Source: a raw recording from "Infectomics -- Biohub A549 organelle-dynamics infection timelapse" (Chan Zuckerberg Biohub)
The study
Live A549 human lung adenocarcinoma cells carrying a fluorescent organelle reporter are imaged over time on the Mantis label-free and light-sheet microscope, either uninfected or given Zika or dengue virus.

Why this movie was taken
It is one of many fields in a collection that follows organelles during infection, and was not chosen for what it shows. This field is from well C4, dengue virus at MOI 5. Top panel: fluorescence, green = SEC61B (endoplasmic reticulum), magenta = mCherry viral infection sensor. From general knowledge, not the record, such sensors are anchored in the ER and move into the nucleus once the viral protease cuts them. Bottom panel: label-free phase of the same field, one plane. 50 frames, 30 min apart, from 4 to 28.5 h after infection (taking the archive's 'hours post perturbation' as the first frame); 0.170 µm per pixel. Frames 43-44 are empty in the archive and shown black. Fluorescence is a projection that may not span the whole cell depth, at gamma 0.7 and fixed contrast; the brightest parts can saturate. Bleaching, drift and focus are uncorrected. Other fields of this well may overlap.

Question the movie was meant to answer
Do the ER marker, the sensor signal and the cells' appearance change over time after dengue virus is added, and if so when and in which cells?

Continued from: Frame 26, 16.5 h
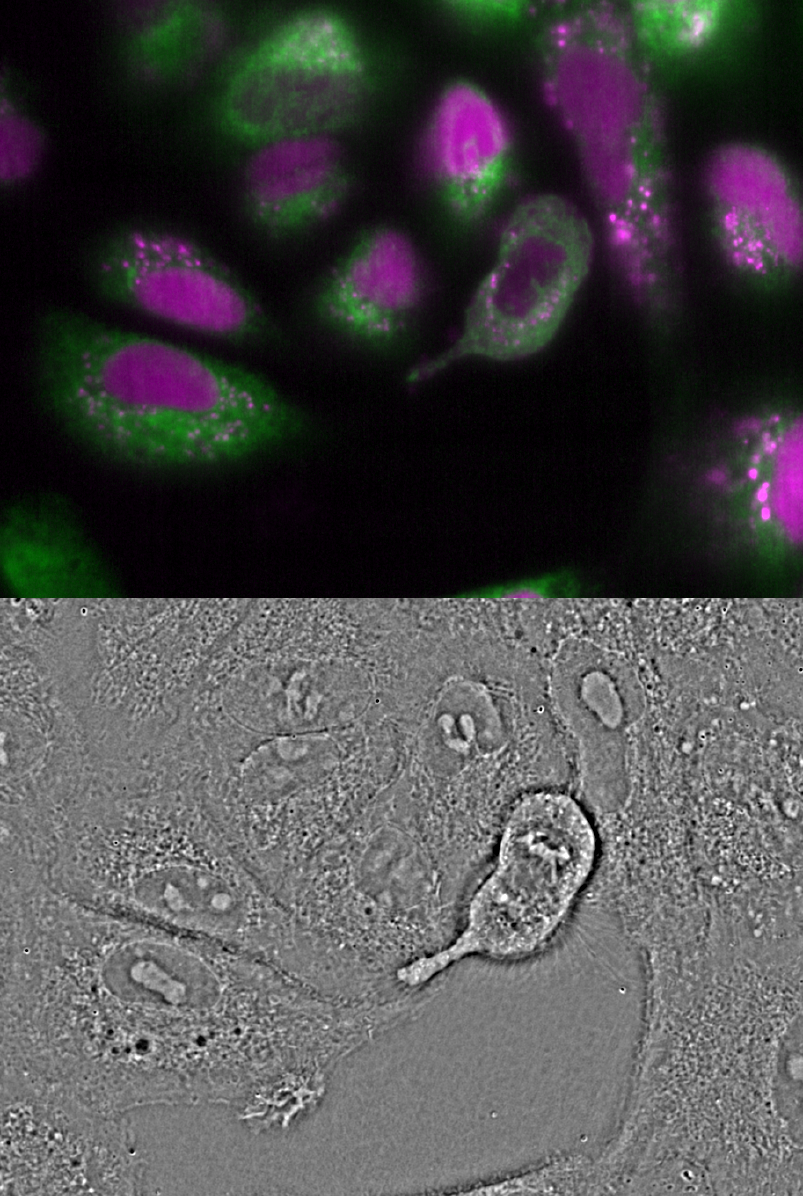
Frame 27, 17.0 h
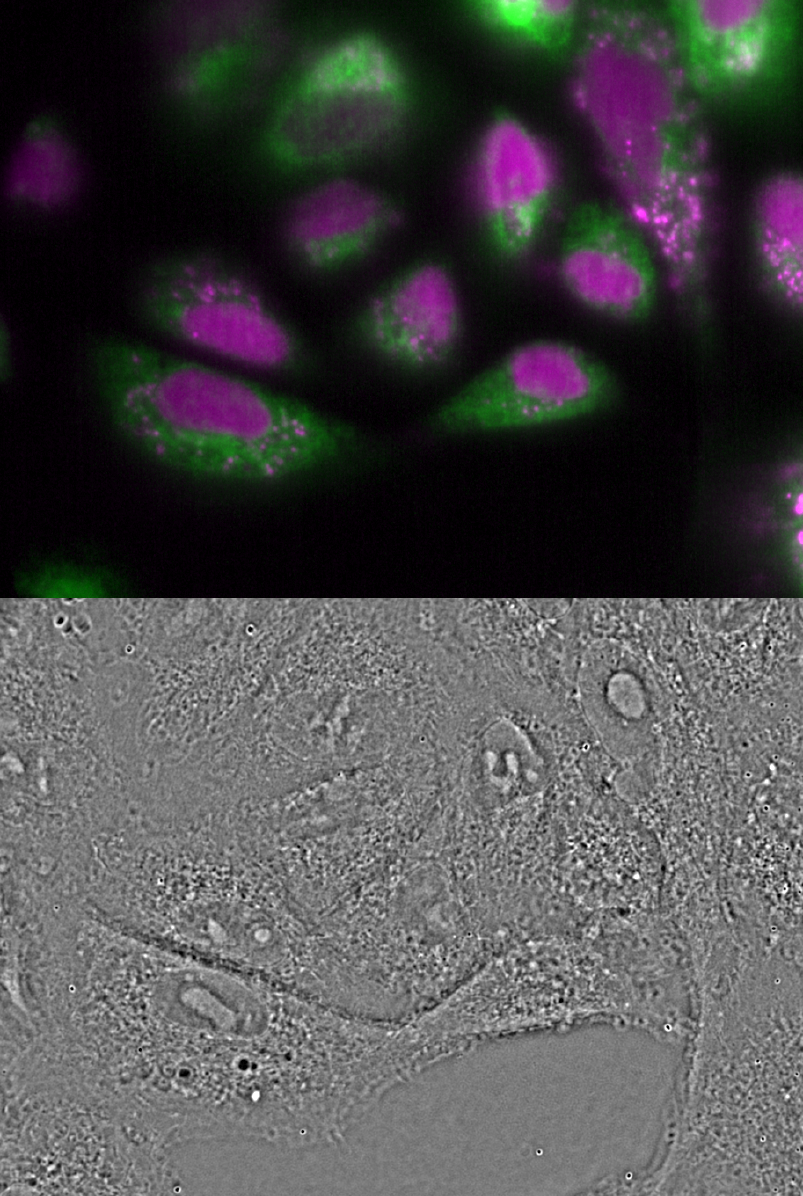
The rounded cell has finished mitosis, and its two daughters have rebuilt nuclei that are already full of mCherry. Between 16.5 and 17.0 h it passed through anaphase and cytokinesis and respread: one daughter lies beside the elongated cell, while the other flattens along the gap's edge, tapering toward the lower-left cell. Both are granular and flat in phase, with no nucleoli yet distinct, as expected soon after division.

The mother's mCherry was spread through the clearing and cytoplasm. It is now concentrated in the daughter nuclei while their cytoplasm shows mainly SEC61B, so released sensor was probably re-imported as the envelopes closed. Half an hour is short for newly cleaved sensor to explain this, so the earlier loss was dispersal. SEC61B again surrounds the nuclei without the coarse network, confirming that the ER change was mitotic and reversible. A cell with probable protease activity can thus still complete division at 17 h.

The upper central nucleus stays the dimmest of the tracked cells, and that part of the field is still blurred, so no change in its sensor can be read here.

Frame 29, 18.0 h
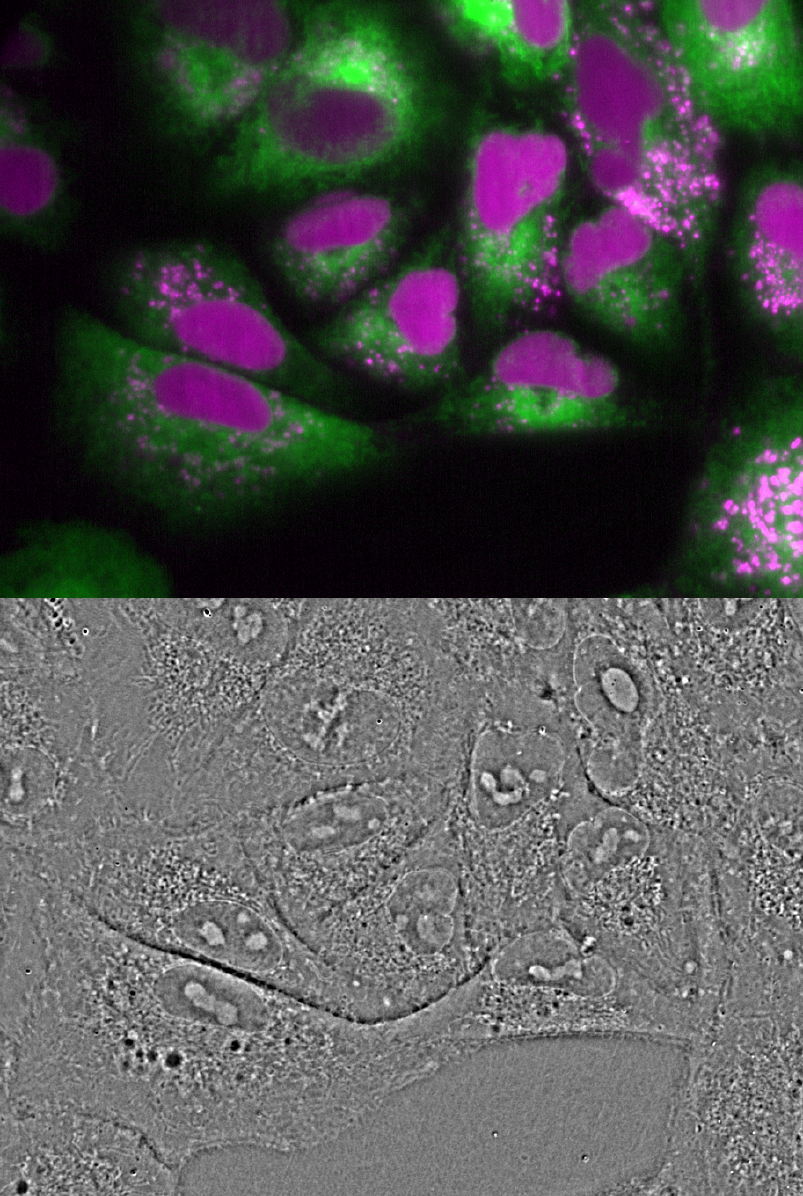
The two new daughters are now back in interphase: their nuclei have swollen and become lobed, and nucleoli are distinct by 18.0 h, so ribosome-producing activity has probably restarted. Their nuclei keep the mCherry they had at 17.0 h. Signal looks stronger across the field too, but focus sharpened at 17.5 h, so I would not read this as a burst of new cleavage.

Each daughter's ER gathers on one side of its nucleus, most densely in the concave side of the gap-edge nucleus, around a small clearing. This is probably the centrosome and Golgi region re-forming as the cell respreads. Dengue also clusters ER membranes beside nuclei, but the upper central cell has an equally bright SEC61B patch beside the dimmest nucleus, so the patch does not track the sensor.

That upper central nucleus shows uniform mCherry again as the image sharpens. It now holds over twice its 12.0 h level and about matches the sensor signal of its own cytoplasm, so its sensor is being released too, probably by the protease, only hours later and to a lower level than in its neighbours.

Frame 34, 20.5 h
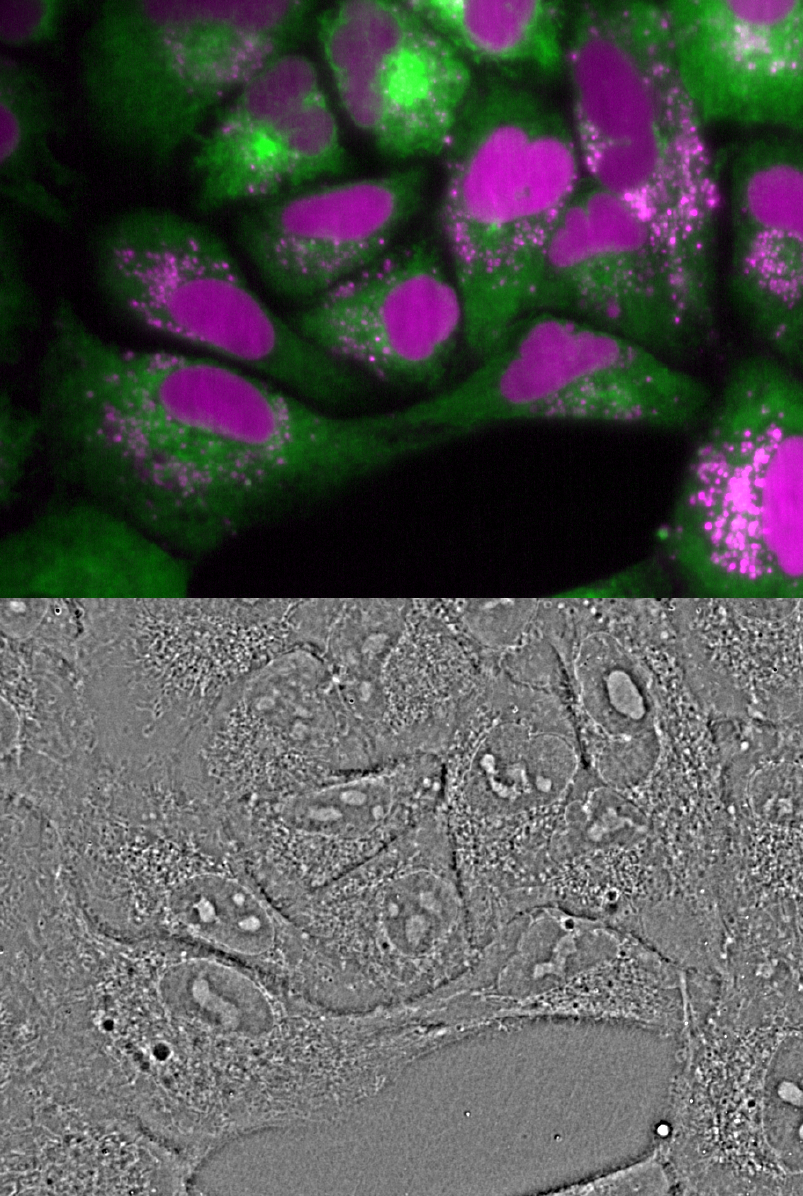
The upper central cell, the latest and weakest sensor responder, has divided. Its nucleus is still enclosed at 18.5 h; by 19.0 h the cell has rounded, with coarse SEC61B around a dark central bar, probably the chromosome plate, and by 19.5 h there are two daughters. They have respread by 20.0 h, and by 20.5 h their lobed nuclei hold dim mCherry, not far above the mother's. So mitosis alone does not fill nuclei with sensor, which favours viral cleavage for the first dividing pair. Before its nucleus began to fill, the mother's cytoplasm held as much sensor as its neighbours', so low supply is an unlikely reason for the dimness; slower or later cleavage fits better.

A compact SEC61B patch already sat beside the mother's nucleus at 18.5 h. Each new daughter gathers another on the side of its nucleus facing away from its sister, probably where the spindle pole's centrosome sat. The gap-edge daughter's patch disperses from 19.5 h as that cell spreads and reaches along the gap, and its upper neighbour's fades too. This reversibility argues for ordinary positioning rather than lasting dengue remodelling in those cells.

The strong responders keep bright nuclei and intact cytoplasm, with no sign of death.

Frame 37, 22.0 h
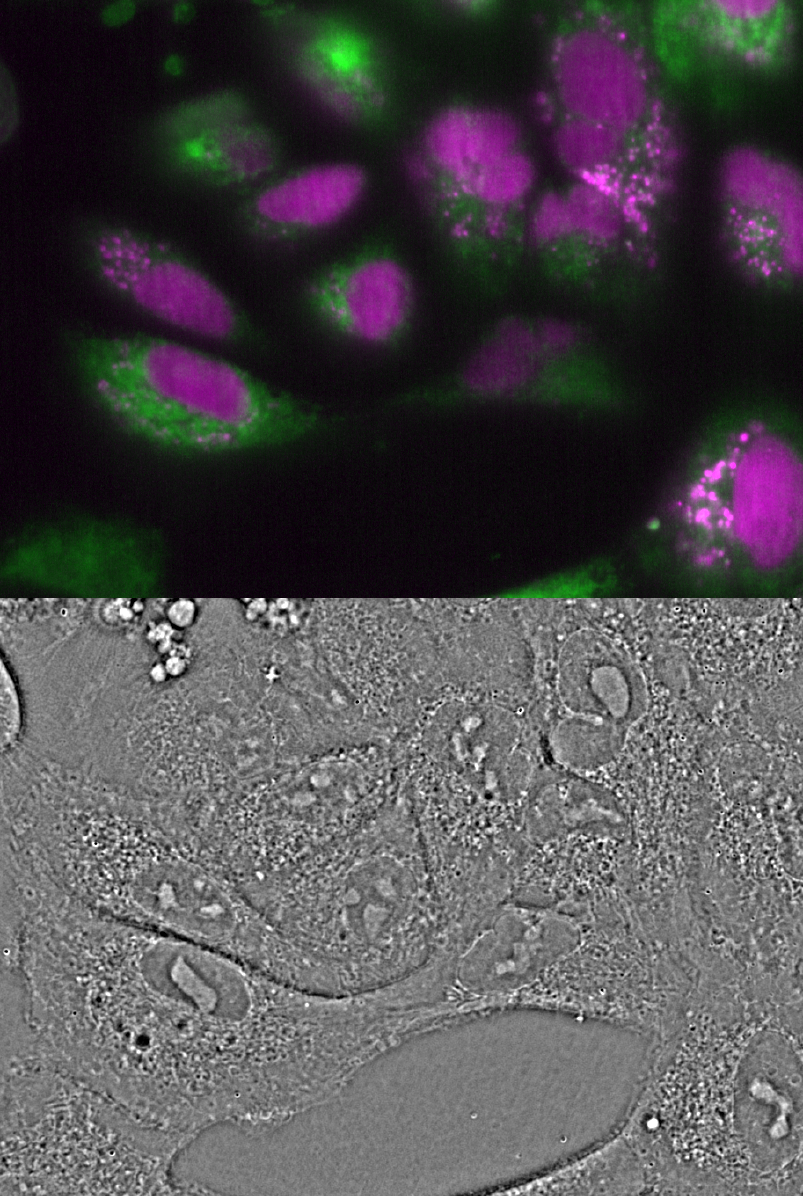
A cell at the island's upper margin has probably broken up. Between 21.5 and 22.0 h a cluster of rounded, refractile bodies appears there, and several carry weak SEC61B, so they are probably cell fragments such as apoptotic bodies rather than inert debris. Their source cell is not visible, so they may have drifted in, and nothing links them to a particular sensor response or to dengue. A rounded cell margin also appears at the left edge; entry into mitosis and detachment would both fit.

The tracked cells remain flat, with distinct nucleoli and nuclear outlines, around a still-open gap. Their SEC61B and nuclear mCherry fade together and blur progressively from 21.0 h, most strongly in the gap-edge cell. This fits loss of fluorescence focus, not ER loss or sensor export.

Despite the blur, the upper central daughters keep compact SEC61B patches beside dim nuclei about 2.5 h after dividing. Such patches can therefore outlast respreading, but still do not track the sensor.

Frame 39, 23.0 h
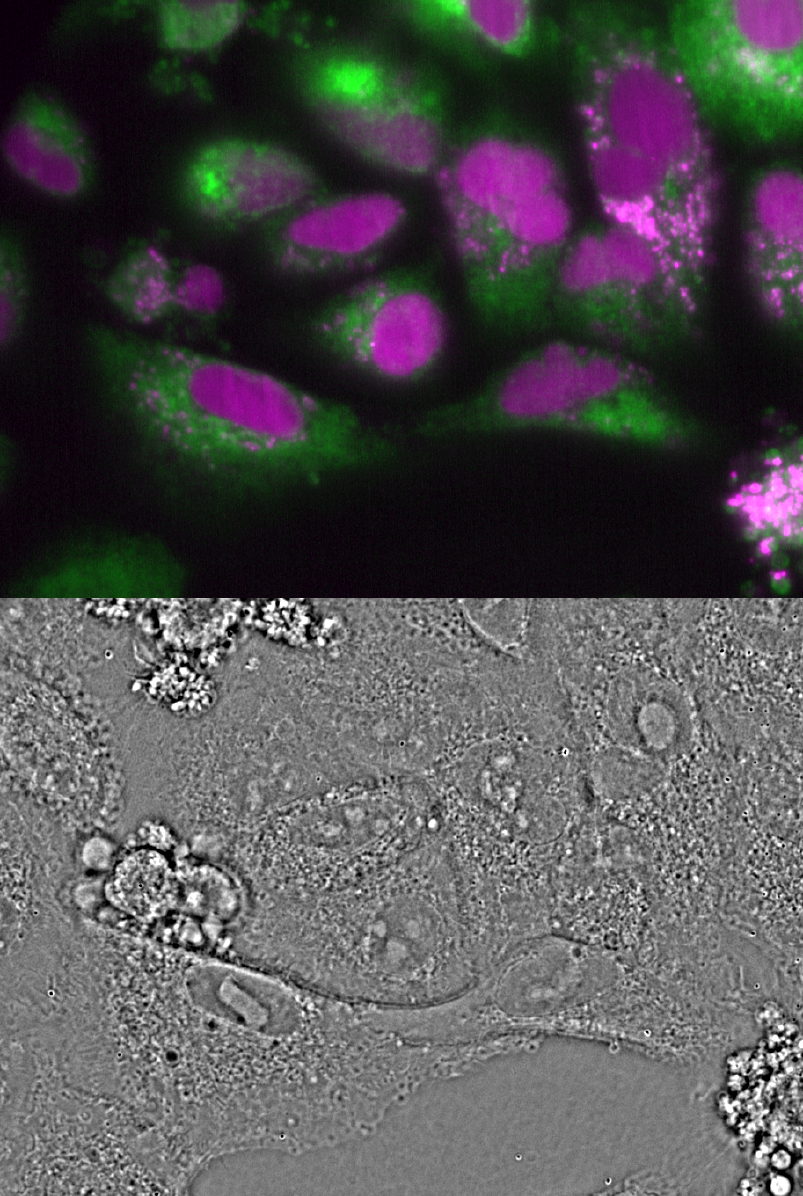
Two strong sensor responders die between 22.5 and 23.0 h, probably by apoptosis. The cell just above the lower-left cell is flat with clear nucleoli at 22.5 h; by 23.0 h it has contracted into a cluster of large blebs. Its mCherry now fills a small round body, probably condensed nucleus, beside a fragment holding puncta and SEC61B. At the right edge, the puncta-rich cell also breaks into refractile bodies, its puncta collapsing into a dense mass. Such blebbing did not accompany the earlier mitoses.

Dengue can trigger apoptosis in other systems, and it is the likelier cause here. Dengue-treated cells that lack the sensor also break up from about 22-23 h, so sensor overload is not required. Uninfected cells imaged the same way rarely do, so imaging stress alone seems insufficient, though an occasional unrelated death cannot be excluded. Both dead cells had bright nuclei, yet so do most survivors, including the lower-left cell, so high signal alone does not predict imminent death.

SEC61B and mCherry sharpen again in the survivors, notably the gap-edge cell, confirming that the earlier fading was focus-related. The left-edge margin belongs to a granular cell with an mCherry-filled nucleus, brought further into view by drift, so neither mitosis nor detachment is supported there.

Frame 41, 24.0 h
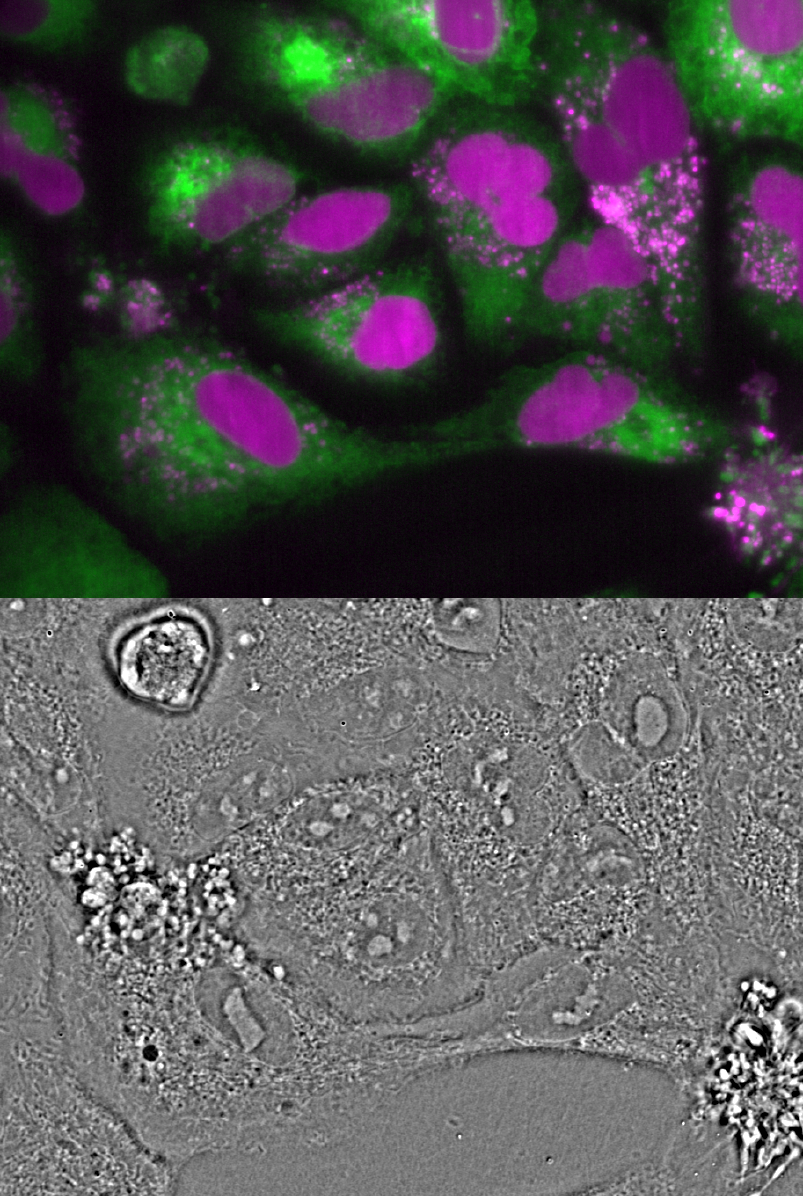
The two dying cells pass from blebbing into terminal breakdown. In the one above the lower-left cell, the small mCherry-filled body is lost by 23.5 h, while the large blebs give way to many fine granules and dim puncta persist. Soluble sensor has probably leaked out as membranes failed, a late stage called secondary necrosis, although the condensed nucleus may instead have detached. The right-edge remains scatter into separate SEC61B-rich and mCherry-rich bodies, so the organelles have come apart.

At the upper margin, the fragment cluster proves to include a larger refractile body, which sheds its rough fringe and becomes smooth and round by 24.0 h. It carries weak SEC61B but no visible nuclear mCherry, so it is probably a swollen corpse rather than a mitotic cell.

Survivors keep intact nuclei and nucleoli. The lower-left cell spreads and the raised border beside it flattens, perhaps filling vacated space. The upper central daughters keep SEC61B patches and dimmer nuclei; fluorescence sharpens at 24.0 h, so stronger signal elsewhere does not prove new cleavage.

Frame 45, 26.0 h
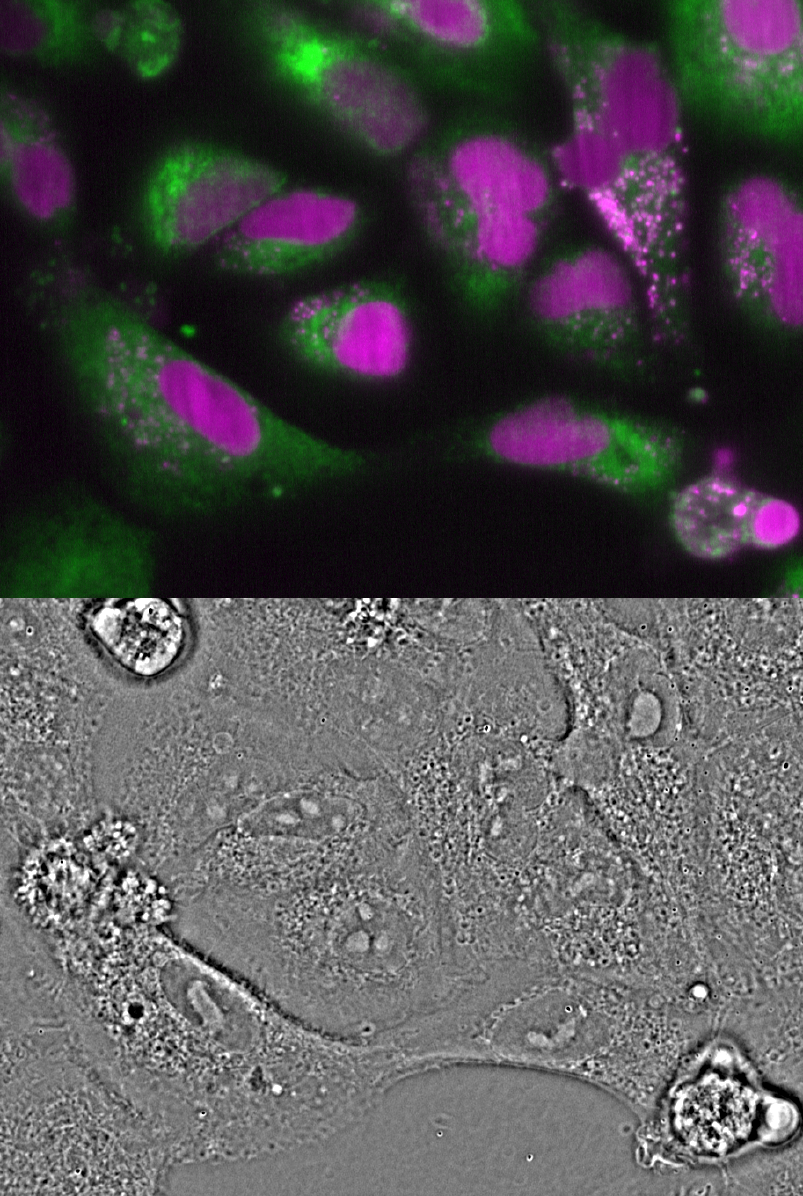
The right-edge dying cell gathers into a compact corpse rather than continuing to disperse. At 24.5 h it is still a spiky, puncta-filled mass held by retraction fibres; by 26.0 h it is a rounded, granular body containing mixed SEC61B and puncta, joined to a smooth sphere filled with mCherry. That sphere is probably condensed nucleus or a bleb whose membrane still retains soluble sensor, so my earlier reading of terminal scattering was too strong. The corpse above the lower-left cell instead loses nearly all fluorescence while its granules persist, as expected after leakage, though it may lie out of focus.

Among survivors, the puncta-rich cell at the upper right pulls in one flank from 24.5 h, and the lower-left cell's inner border thickens into a ridge. Both keep nuclei and nucleoli, so this is contraction or retraction, not yet death. Other cells' dimmer ER margins are mostly focus, because phase still shows their thin sheets. The upper central daughters' nuclei stay dim; one keeps its compact SEC61B patch, while the other's spreads into a crescent.

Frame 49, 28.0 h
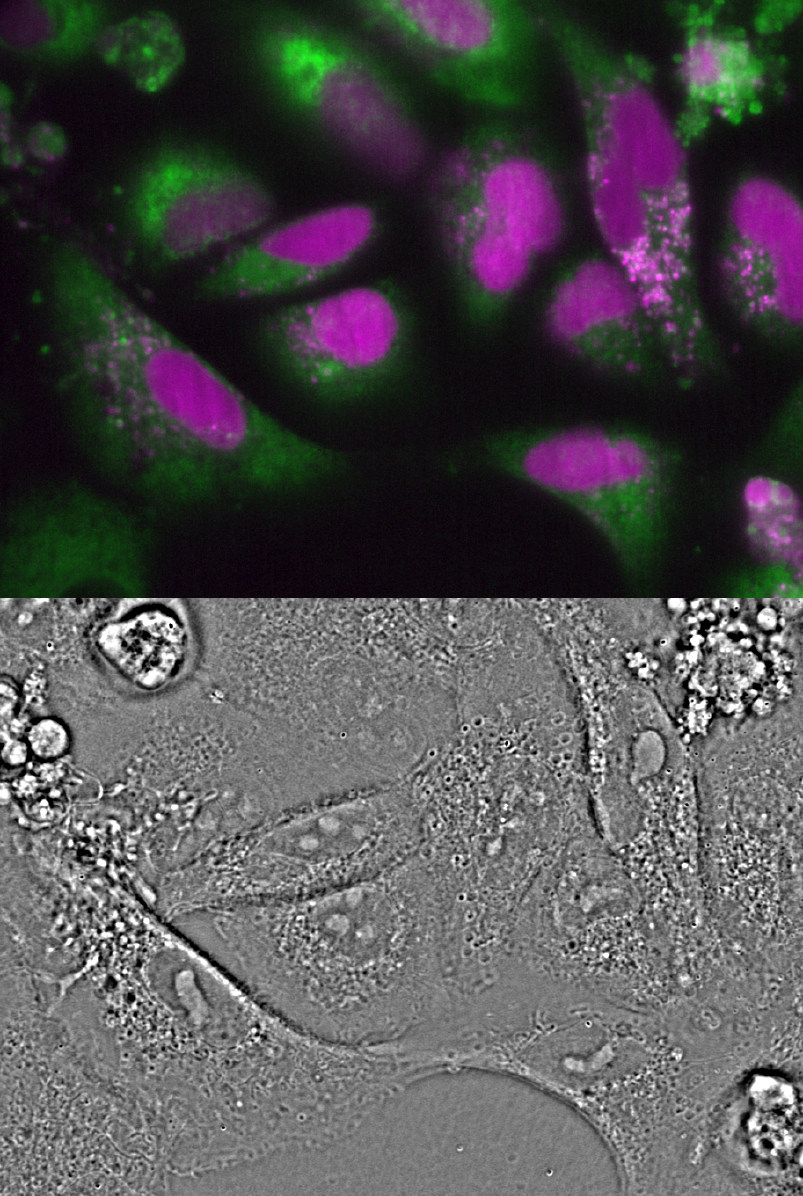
Two more sensor-positive cells die, so death is spreading among the responders. The upper-right corner cell is spread and intact at 26.5 h; by 27.0 h it has abruptly contracted, leaving the ground beside its neighbour, with its ER packed into a coarse mass, and by 27.5 h it blebs. By 28.0 h its large mCherry-filled nucleus has been replaced by a small mCherry-containing body among SEC61B-rich fragments, which fits apoptosis with nuclear condensation and ER packed into blebs. Between 27.0 and 27.5 h the left-edge cell gives way to refractile bodies with weak SEC61B and mCherry puncta; an mCherry-filled body is just visible at the field's edge at 27.5 h but not at 28.0 h, through leakage or movement out of view. Late dengue-induced apoptosis is the likelier cause, because such deaths are rare in uninfected cells and occur without the sensor in dengue-treated ones, but no death marker shows it directly.

The dimmer upper central daughters survive, yet so do many bright cells. The puncta-rich cell narrows further, and its protruding nuclear lobe is drawn in alongside the main nucleus with the nucleolus intact, so it is still contracting rather than dying. The corpse beside the lower-left cell disperses into loose granules. The gap-edge cell's perinuclear ER loosens as it extends along the gap, again arguing against fixed viral remodelling there.

